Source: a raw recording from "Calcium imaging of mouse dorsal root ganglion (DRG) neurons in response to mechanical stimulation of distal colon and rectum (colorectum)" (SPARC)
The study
The authors remove mouse colorectum with its spinal nerves and DRGs (T12 to S1), keep them alive in 32–34°C Krebs solution, and stimulate the colorectum mechanically (distension, mucosal shear) and chemically (acidic hypertonic solution, inflammatory soup), to characterise the sensitivity of colorectal sensory neurons and locate them in the ganglia.

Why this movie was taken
It is one of many recordings, each of a ganglion during a stimulus. Here: L6 ganglion, mouse 20200901, saline group (sex and age not given), graded colorectal distension (15 to 60 mmHg, read from the file name). "Lyr2" is not explained; a Lyr1 recording also exists. VGLUT2 sensory neurons express GCaMP6f (brighter when calcium rises); few of a ganglion's neurons serve the colon. Widefield. Left: fluorescence as deposited, reduced in size. Right: same field, aligned, each spot's rise over baseline relative to its surroundings (black none, white 7%), lightly smoothed; it hides whole-field changes, and movement, focus shifts or debris can light it up; rings or crescents are probably dust. 175 frames, one in 7 of 1225, so brief events can be missed. No time stamps; complete recordings in the series last about 30–35 s. Stimulus times and scale are not recorded.

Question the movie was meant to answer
Do any cells in this ganglion change their calcium signal during colorectal distension, and if so where and when?

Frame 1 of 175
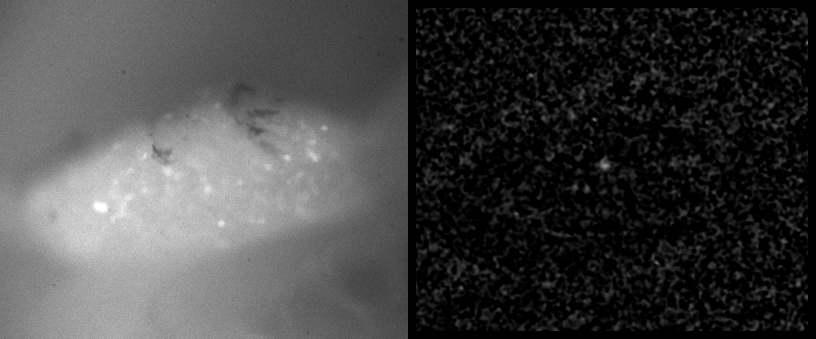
This is an L6 dorsal root ganglion, a spindle-shaped cluster of sensory cell bodies joined to nerve at its ends. Each neuron has one axon that splits, one branch running to the periphery and the other to the spinal cord. In mice, L6 supplies much of the colorectum's pelvic nerve innervation. Stretching the gut wall normally depolarises mechanosensitive endings there; spikes travel to the ganglion and invade the cell body, where voltage-gated channels admit calcium. GCaMP6f in the VGLUT2 neurons then brightens, so the cell body reports firing that began in the gut. Graded distension should test which few neurons respond, and perhaps at what pressure.

At the start the ganglion is largely quiet. Scattered cell bodies, including a particularly bright one toward one end, stand out in raw fluorescence but show no matching rise over baseline, so their brightness probably reflects GCaMP level, resting calcium or depth. The haze around them is expected from out-of-focus neurons in widefield. The dark branched patches at the upper edge are probably pigment cells in the capsule.

One soma-sized spot mid-ganglion is modestly above baseline. It may be a neuron with ongoing activity or recovering from earlier firing, but one frame cannot exclude a focus shift or link it to distension.

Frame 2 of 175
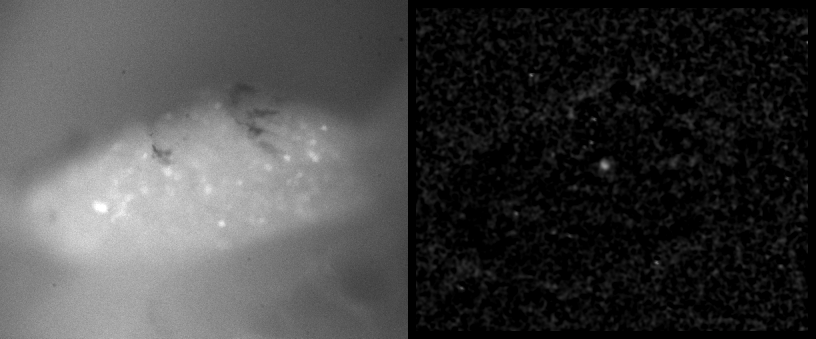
The ganglion remains largely quiet, with no new soma-sized calcium rise. The mid-ganglion spot is still above baseline and now looks rounder and slightly clearer, so it was not single-frame noise. If complete recordings last 30–35 s, only about 0.2 s separates these frames. Somatic calcium normally clears more slowly than that, as pumps and mitochondria remove it and GCaMP6f releases it, so a neuron that had fired could easily stay bright this long. The small gain in clarity is too slight to show fresh firing.

No distinct bright cell body stands out at that place in the raw fluorescence. The source could be a dim or deep neuron, but dust or a focus change remains possible. A faint band along the ganglion's upper margin probably reflects slight tissue movement, and the scattered pinpoints are too small to be cell bodies. Nothing yet indicates a response to distension.

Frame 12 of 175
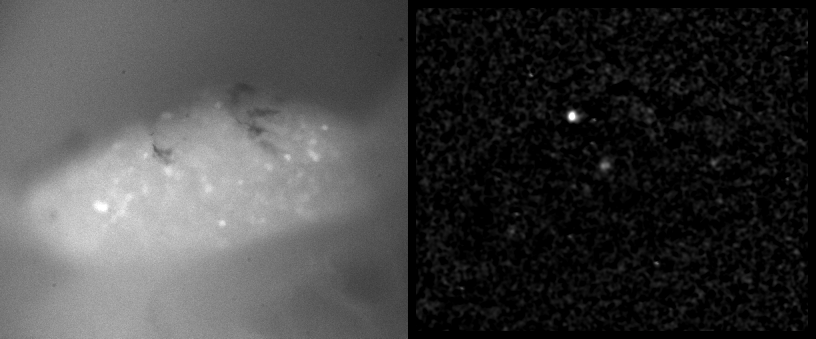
One neuron at the ganglion's upper margin, near the smaller pigmented patch, is probably beginning to fire. Its compact, soma-sized spot is barely above baseline at first, then climbs frame by frame from about frame 7 and reaches the top of the 7% display range. The climb takes just over 1 s if the recording lasts 30–35 s. A GCaMP6f rise from a single spike takes less than 0.2 s (PMC6709205), so this ramp suggests a train of spikes, each adding calcium through voltage-gated channels before the last has been cleared.

As the neuron brightens, the whole ganglion begins to shift by about a tenth of a soma width. In other distension recordings of this series the ganglion moves in four steps, the first starting at about this time, so the tug probably comes from the first pressure step (15 mmHg in an earlier protocol, PMC6513768). Firing at that pressure would suit a low-threshold afferent in the gut muscle. The shift is too small to build such a round spot, and no matching dark edge appears beside it. Chance timing of spontaneous firing remains possible.

The mid-ganglion spot persists with no sign of renewed firing. A smaller, weaker spot near the bright somata at the end opposite the brightest cell starts to rise in the last frames. Most other cell bodies stay quiet, so this is not ganglion-wide activation.

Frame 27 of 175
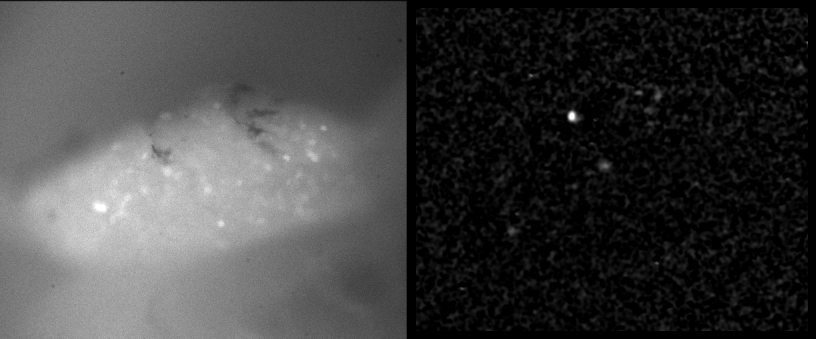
The neuron at the upper margin is probably still firing, but beginning to slow. Its soma stays at the top of the display range for about 3 s if the recording lasts 30–35 s. The raw fluorescence, which is not clipped, peaks around frames 18–20 and has eased by about a fifth by the end. A rise from one short burst would probably have decayed much further, so continued spikes are likely replacing most of the calcium that pumps remove. The ganglion stays slightly displaced throughout, so tension from the gut has probably not been released. A slow easing under steady tension would suit a slowly adapting stretch afferent.

Near the bright somata at the end opposite the brightest cell, a small spot peaks about 0.5 s into the interval and is gone roughly a second later, without the tissue moving back. This rise and fall in place could be a brief burst in a small or deep neuron, though it is narrower than the upper-margin soma.

Two weak, small spots appear partway through beside the larger pigmented patch. They coincide with its dark, high-contrast branches, so slight local movement explains them better than newly recruited neurons. The mid-ganglion spot is a little dimmer, consistent with slow calcium clearance or a focus change.

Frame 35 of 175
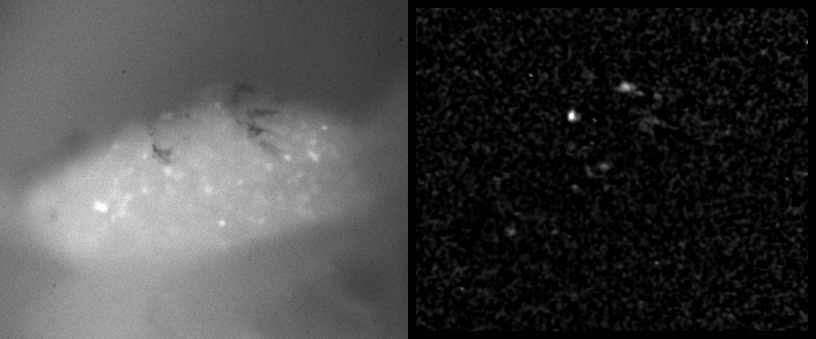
The neuron at the upper margin keeps its calcium high, at about two-thirds of its peak in raw fluorescence, for another 1.5 s or so if the recording lasts 30–35 s. Partway through, the ganglion moves most of the way back toward its starting position, as expected if the first pressure step has just been released. The soma does not drop at once. It may still be firing, or its calcium may simply take longer to clear than the gut takes to relax. Its position and shape hold while the tissue moves back, which makes a calcium signal more likely than an edge artefact.

Beside the larger pigmented patch, weak spots strengthen over successive frames and merge into an elongated streak, while a diffuse patch lies deeper among the dark branches. The streak covers about twice the area of a soma, so it is not one rounded neuron. It brightens steeply as the ganglion moves back, but has no matching dark edge and that movement is small, so a simple shift of the whole ganglion does not explain it. Local movement of the pigment or capsule, or cells partly hidden beneath it, could.

The mid-ganglion spot fades and becomes irregular, with a faint neighbour appearing late. That change of shape favours a focus or position change over simple calcium clearance. No further neuron clearly joins in.

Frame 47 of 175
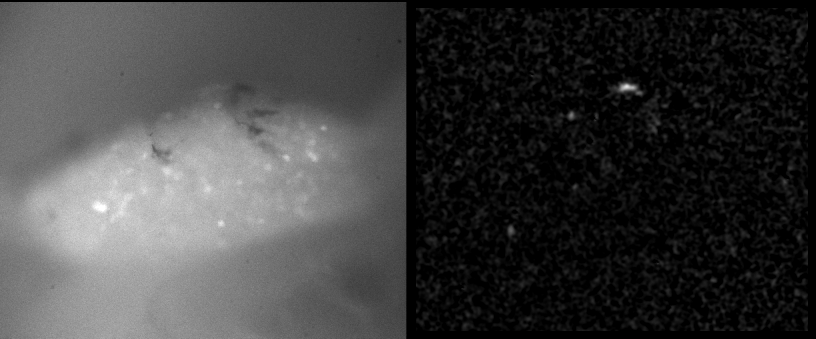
The neuron at the upper margin is probably clearing its calcium after firing slowed or stopped. Its spot stays compact and in place but fades from the top of the display range to only modestly above background, over roughly 2 s if the recording lasts 30–35 s. With fewer spikes opening calcium channels, pumps and mitochondria would outpace entry. This rise, plateau and gradual fall is what a bout of firing would produce, so a calcium response becomes more likely.

The fade starts after the ganglion has moved back, which suits release of the first pressure step. About a second into the interval the whole ganglion shifts again, further than before, by about a third of a soma width, and stays there. This is probably the second step, yet the neuron goes on dimming. Its ending may have adapted, or the first bout may not have been driven by pressure at all.

The streak beside the larger pigmented patch stays bright as this neuron fades and barely changes as the ganglion shifts. It is therefore neither a simple displaced edge nor, being elongated with a small tail, a single firing soma. The mid-ganglion patch fades almost to background. A faint, steady spot near the brightest cell body, already present at the start of this interval, shows no clear onset.

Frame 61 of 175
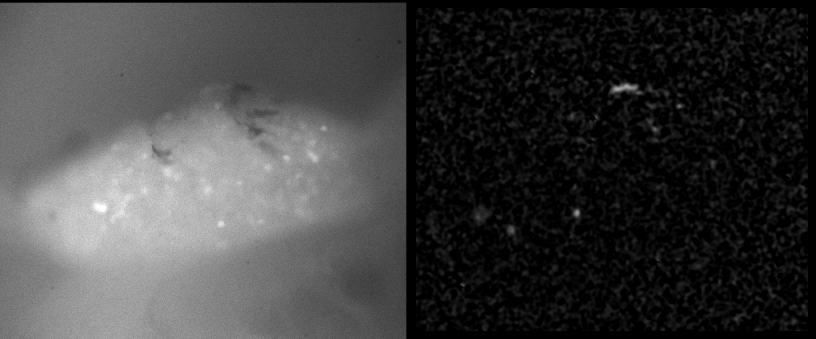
A second neuron, in the ganglion's middle toward the margin opposite the pigment, has probably fired a short burst. Its compact, soma-sized spot is absent at first, appears within about 0.6 s if the recording lasts 30–35 s, peaks over the next half-second or so, then dims over about another second but is not yet gone. Rapid entry through voltage-gated channels followed by slower clearance would give this shape, whereas a lasting displacement would not. No bright soma marks the place in raw fluorescence, so the neuron may be dim or deep.

The burst begins more than a second after the ganglion's second shift, while the tissue is holding still. Movement therefore does not cause it. If the shift marks a pressure step, this neuron responds with a delay, or fires for another reason. The upper-margin neuron has meanwhile fallen almost to background, so the two are active at different times and could differ in threshold or adaptation.

Near the bright somata at the end opposite the brightest cell, a small spot rises in the last half-second or so, possibly another weak burst. A faint, diffuse patch near the brightest cell body appears alongside the second neuron's transient but does not fade with it; it could be a deep neuron or a focus change. The streak by the larger pigmented patch lengthens although the ganglion is still, so its cause is local and remains unclear.

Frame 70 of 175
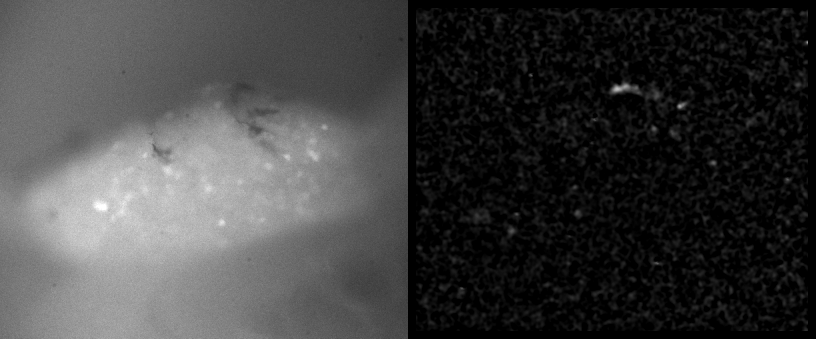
The upper-margin neuron probably fires again, more weakly. From a faint residue, its spot brightens within about half a second if the recording lasts 30–35 s, stays compact for another half-second or so, then drops to background by the end. A short spike train would add less calcium than the earlier bout, letting pumps clear it sooner. The rise begins just before the ganglion moves back from its second shift and peaks as it does so. Firing around release of a pressure step could explain this, as could spontaneous firing. The spot sits at the same place with the same soma size as before, which makes a tissue shift the weaker explanation.

The second neuron keeps clearing its calcium without rebrightening and reaches roughly a third of its peak. Its decline while the other rises argues against one shared focus change causing both. The small spot near the bright somata at the opposite end from the brightest cell dips and rises again, as repeated weak firing would.

The diffuse patch near the brightest cell body weakens, so its earlier persistence may have been slow clearance from a deep neuron, or focus drift. Around the larger pigmented patch, the streak becomes arched without following the ganglion's movement, and a small pointed spot, narrower than a soma, strengthens. Neither looks like a firing cell body.

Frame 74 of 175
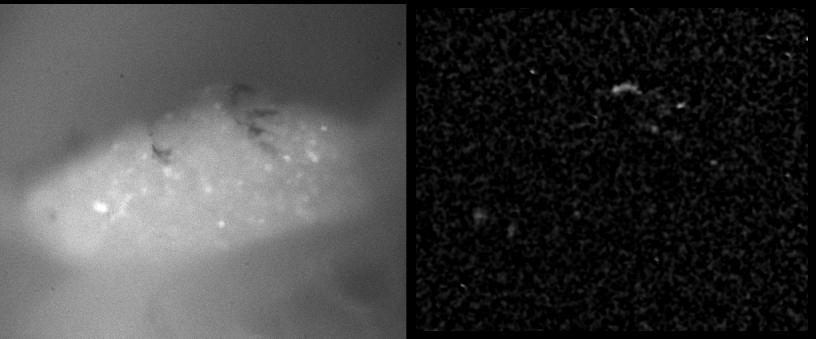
The ganglion is mostly quiet, with no clear new firing, although the gut has probably just been stretched again. In the last two frames the whole ganglion moves abruptly by about half a soma width, and specks outside it, where there are no neurons, light up. Other distension recordings in this series show a similar shift at nearly the same time, so this probably marks the start of the third pressure step. No neuron brightens with it yet.

The upper-margin neuron stays at background over roughly 0.7 s if the recording lasts 30–35 s, so its weaker second bout has ended without another spike train bright enough to see. The second neuron leaves only a faint trace, as expected while pumps finish removing its calcium.

The diffuse patch just beyond the brightest cell body, toward that end of the ganglion, becomes slightly stronger and more compact, then holds. That weakens my earlier suggestion that it was simply clearing calcium. A deep neuron firing weakly could do this, but it coincides with the ganglion's movement. The arched streak and pointed spot by the larger pigmented patch persist without a calcium-like rise and fall and change little with the shift, so their cause stays unclear.

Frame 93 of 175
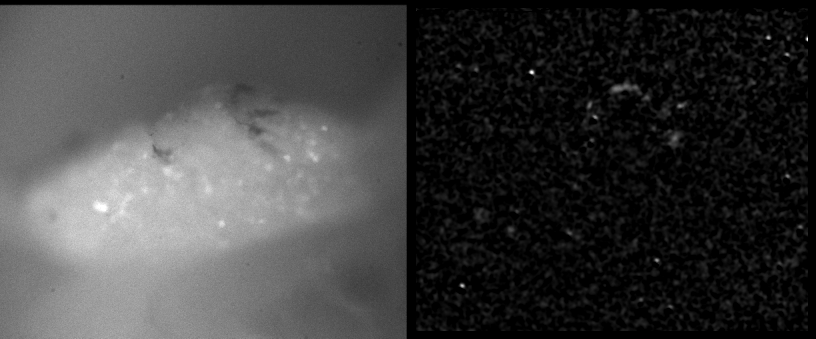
Both active neurons probably fire again, weakly, while the ganglion is held displaced by what is probably the third pressure step. The second neuron, in the ganglion's middle toward the margin opposite the pigment, climbs from its faint residue into a compact spot over about 1.6 s if the recording lasts 30–35 s, then falls to background within roughly another 1.5 s. This repeat at the same site strengthens the case for a calcium-active cell.

The upper-margin neuron shows two faint, soft rises at its old site, each lasting about a second or a little more and each falling back in place. They are far weaker than its first bout, so at most a few spikes arrive. The tissue stays nearly still between and during them, which makes movement an unlikely cause. A larger pull on the ganglion has thus brought less firing than the small first one, as an adapted ending might, or a cell not tied to pressure.

Near the bright somata at the end opposite the brightest cell, the small spot rises over about a second and is nearly gone a second or so later. It brightens beside those somata without any dark edge, so a third weakly active neuron is possible. The diffuse patch beside the larger pigmented patch grows, perhaps through local movement, and the patches near the brightest cell weaken.

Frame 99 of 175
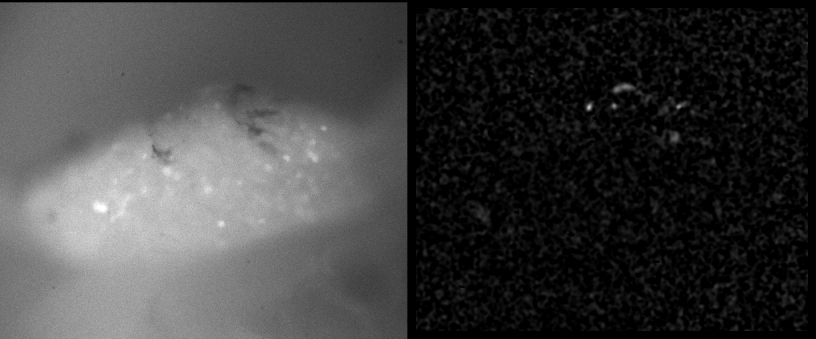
The ganglion is probably settling back as the third pressure step is released, with no clear new firing of the two active neurons. Specks outside it, where there are no neurons, hold for several frames and then fade together within about 0.4 s, if the recording lasts 30–35 s, as the whole ganglion moves most of the way back.

Along the upper margin, between the two pigmented patches, one spot strengthens and becomes compact, and another appears closer to the larger patch. Both start to brighten while the tissue is still held in place, so the settling did not start them, and neither has a dark partner. Each covers only about half the area of the neurons seen firing so far. The compact one also creeps by a fraction of a soma width as it brightens and lies about two and a half soma widths from the upper-margin neuron, so it is a separate source. A small process, part of a hidden cell, or a bright particle on the capsule could look like this; a later rise and decay in place would favour calcium.

The diffuse patch beside the larger pigmented patch shrinks but outlasts the specks, leaving a deep neuron with slowly clearing calcium possible. The second neuron stays quiet, so its weaker bout has ended.

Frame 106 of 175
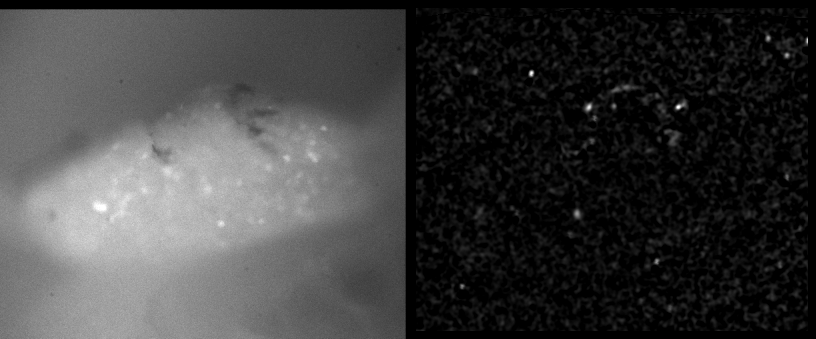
The neuron in the ganglion's middle, toward the margin opposite the pigment, is probably firing again. A compact, soma-sized spot is absent at first, then appears and climbs over about 0.6–0.8 s if the recording lasts 30–35 s, with no decay yet. It lies at the second neuron's site, well within a soma width, so this is probably that cell's third bout. Successive spikes adding calcium faster than pumps remove it would give such a climb. It begins less than a second after the ganglion settled back and before the next shift, while the tissue is steady. Movement is therefore an unlikely cause, and the bout does not wait for a new stretch, which points to spontaneous firing or to a response after release.

In the last frame the whole ganglion jumps by more than a soma width and specks outside it light up. This is the largest shift so far and probably marks the fourth and strongest pressure step. The diffuse patch beside the larger pigmented patch breaks up with this jump, weakening the deep-neuron reading.

The compact spot between the pigmented patches passes through the jump without dimming, so it is not simply an edge moved by it. It is a separate source from the upper-margin neuron, which stays quiet. The pointed spot beyond the larger patch strengthens but keeps its tail and small size, unlike a firing soma.

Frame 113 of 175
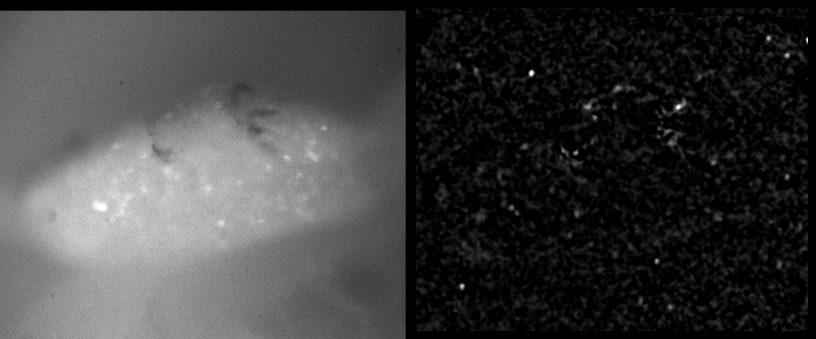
The neuron in the ganglion's middle, toward the margin opposite the pigment, has probably stopped or slowed its firing and is clearing calcium. Its spot holds near its peak for two or three frames, then dims in place to a little over half over about 0.9 s if the recording lasts 30–35 s, and is still faintly visible at the end. With fewer spikes, pumps and mitochondria would outpace entry. Bright specks outside the ganglion stay lit as it fades, so the tissue has not simply moved back. The cell is thus quietening while the gut is probably held at the highest pressure, which is not what a sustained pressure response would do.

Near the bright somata at the end opposite the brightest cell, the small spot rises again in the last half-second or so, possibly another weak burst. The upper-margin neuron stays quiet despite the large pull on the ganglion.

The compact spot between the pigmented patches becomes irregular and trails toward the arch. Its shape changes while fragments sharpen along both pigmented patches, so local movement affects it; it lies apart from the upper-margin neuron and says nothing about that cell. The tailed spot beyond the larger patch persists.

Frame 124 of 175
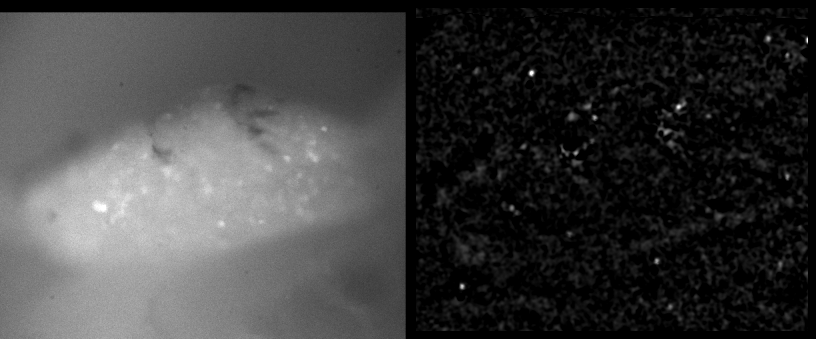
The upper-margin neuron beside the smaller pigmented patch is probably firing again. A rounded, soma-sized patch is absent for most of the interval, appears within about 0.4 s if the recording lasts 30–35 s, and then levels off. It lies at that neuron's own site and matches its earlier size, so this is the same cell. Spikes arriving from the periphery could load a soma this quickly, and the small rise suggests only a few of them. It comes about 3 s after the ganglion's large jump, while the gut is probably held at its highest pressure, so the link to distension is loose.

Movement is a weaker alternative. The ganglion creeps only slightly here, its margin around the neuron does not shift, and no dark edge appears beside the patch. The faint band along the opposite margin and the unchanging crescent around the smaller patch do reflect the held displacement. A later fall in place would favour calcium further.

The second neuron finishes fading to background about a second into the interval, completing its third bout, and shows no new one. The small spot near the bright somata at the end opposite the brightest cell holds for about a second, then fades. The streak and the tailed spot weaken slightly.

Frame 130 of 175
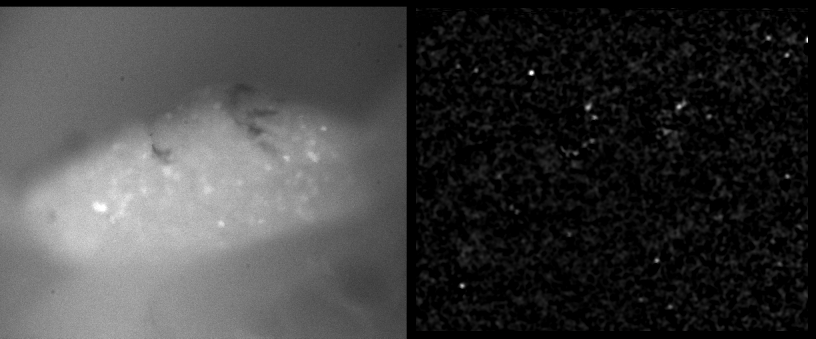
The upper-margin neuron has probably stopped firing and cleared its calcium. Its soft patch dims in place over about a second if the recording lasts 30–35 s and is gone just before the tissue next shifts. A few spikes followed by calcium clearance would do this, and because the fall comes while the ganglion is still held in place, movement back cannot explain it. The event is brief and weak compared with the neuron's first bout, so firing was not sustained under what is probably the highest pressure.

At the end the ganglion moves about halfway back at once, and the fragments around both pigmented patches and the band along the opposite margin weaken together. Neurons clearing calcium would not be expected to dim in step with pigment edges, so these mark displacement that is now relaxing. This probably signals release of the fourth pressure step. The compact spot between the patches tightens at the same time; its focus or position may be changing, and it is a different source from the upper-margin neuron. The second neuron shows no new bout.

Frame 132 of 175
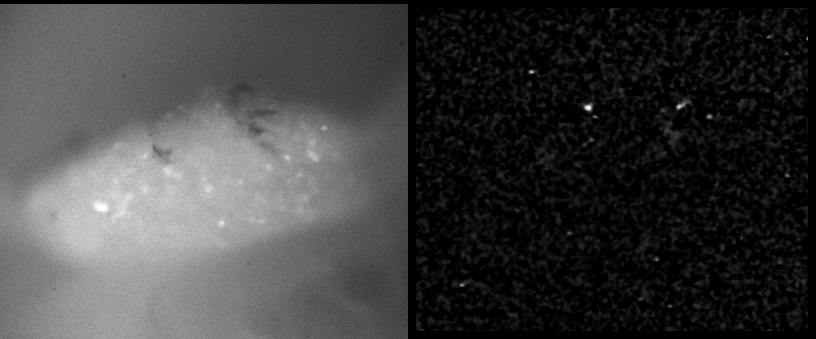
Neither of the two active neurons is clearly firing as the ganglion continues to move back, probably after release of the last pressure step. The upper-margin neuron is at background and the second neuron has at most a trace.

The change is in the compact spot between the two pigmented patches. It strengthens in two successive steps over about 0.4 s if the recording lasts 30–35 s, while its small neighbour weakens. A short spike train could load a soma with calcium at this rate, but this spot is only about half the area of the neurons seen firing, and it lies about two and a half soma widths from the upper-margin neuron, so it is not that cell firing again. Specks outside the ganglion and fragments around the smaller pigmented patch fade over the same frames, so the tissue is still moving. A small bright structure could brighten by coming into focus. Its later time course will matter more than this rise.

By the larger patch, the tailed spot barely changes and the diffuse area softens, so neither suggests a neuron starting to fire.

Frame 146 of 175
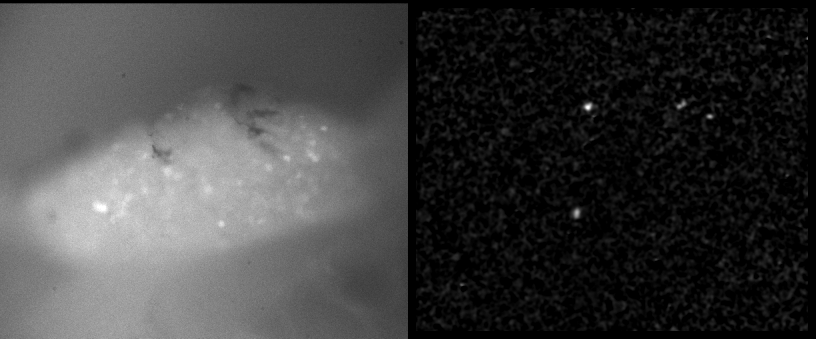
The neuron in the ganglion's middle, toward the margin opposite the pigment, is probably firing again. Its compact, soma-sized spot is absent at first, appears faintly within about half a second, pauses, then strengthens in place, climbing for about 2.5 s in all if the recording lasts 30–35 s, with no decay yet. It lies at the second neuron's site, so this is probably that cell's fourth bout. The slow climb suggests a spike train adding calcium faster than pumps remove it. The ganglion has almost stopped moving, so movement is an unlikely cause. The bout follows probable release of the last pressure step rather than a stretch, which again suits spontaneous firing or a response after release.

The spot between the pigmented patches, separate from the upper-margin neuron, brightens to a peak and then eases slightly while the tissue is still. Its calcium could be high, but its small size leaves a bright particle or process on the capsule possible.

Among the bright somata near the end opposite the brightest cell, another narrow spot strengthens gradually, peaks partway through and begins to ease. A weakly firing neuron could do this, but it is much narrower than a soma, so its source is uncertain. The diffuse patch beside the larger pigmented patch fades almost to background, whereas the tailed spot persists.

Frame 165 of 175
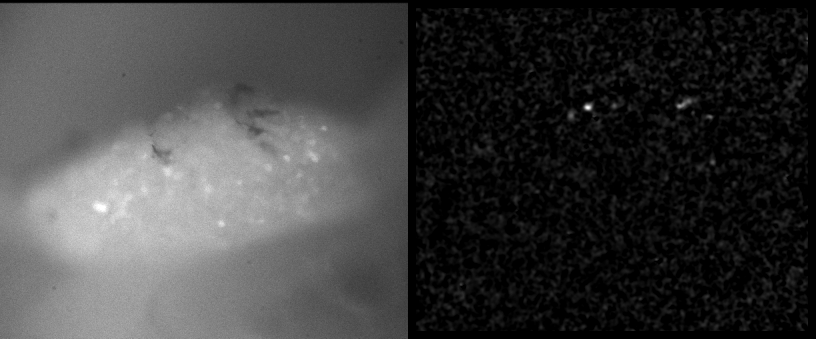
The neuron in the ganglion's middle, toward the margin opposite the pigment, has probably stopped firing and cleared its calcium. Its spot stays bright for about another 1.1 s if the recording lasts 30–35 s, then dims in place to almost nothing over the next 1.3 s or so and is gone by the end. Pumps and mitochondria outpacing entry once spikes stop would give this fall. It completes a fourth rise and decay at the same site.

The upper-margin neuron probably fires weakly twice more. A soft, soma-sized patch at its original site rises and fades over about 2 s, then returns toward the end. The ganglion holds still throughout, so movement is an unlikely cause. Both neurons are therefore active after the last probable pressure step has been released, and their activity here is better explained by ongoing, spontaneous or after-stimulus firing than by a stretch.

The bright compact spot between the pigmented patches, beside this patch, changes little. It is a separate source, and without a clear decay a small structure on the capsule fits it as well as a firing cell. The streak by the larger pigmented patch lengthens, favouring local movement. The small spot near the bright somata at that end returns for over 2 s, as weak firing there would allow.

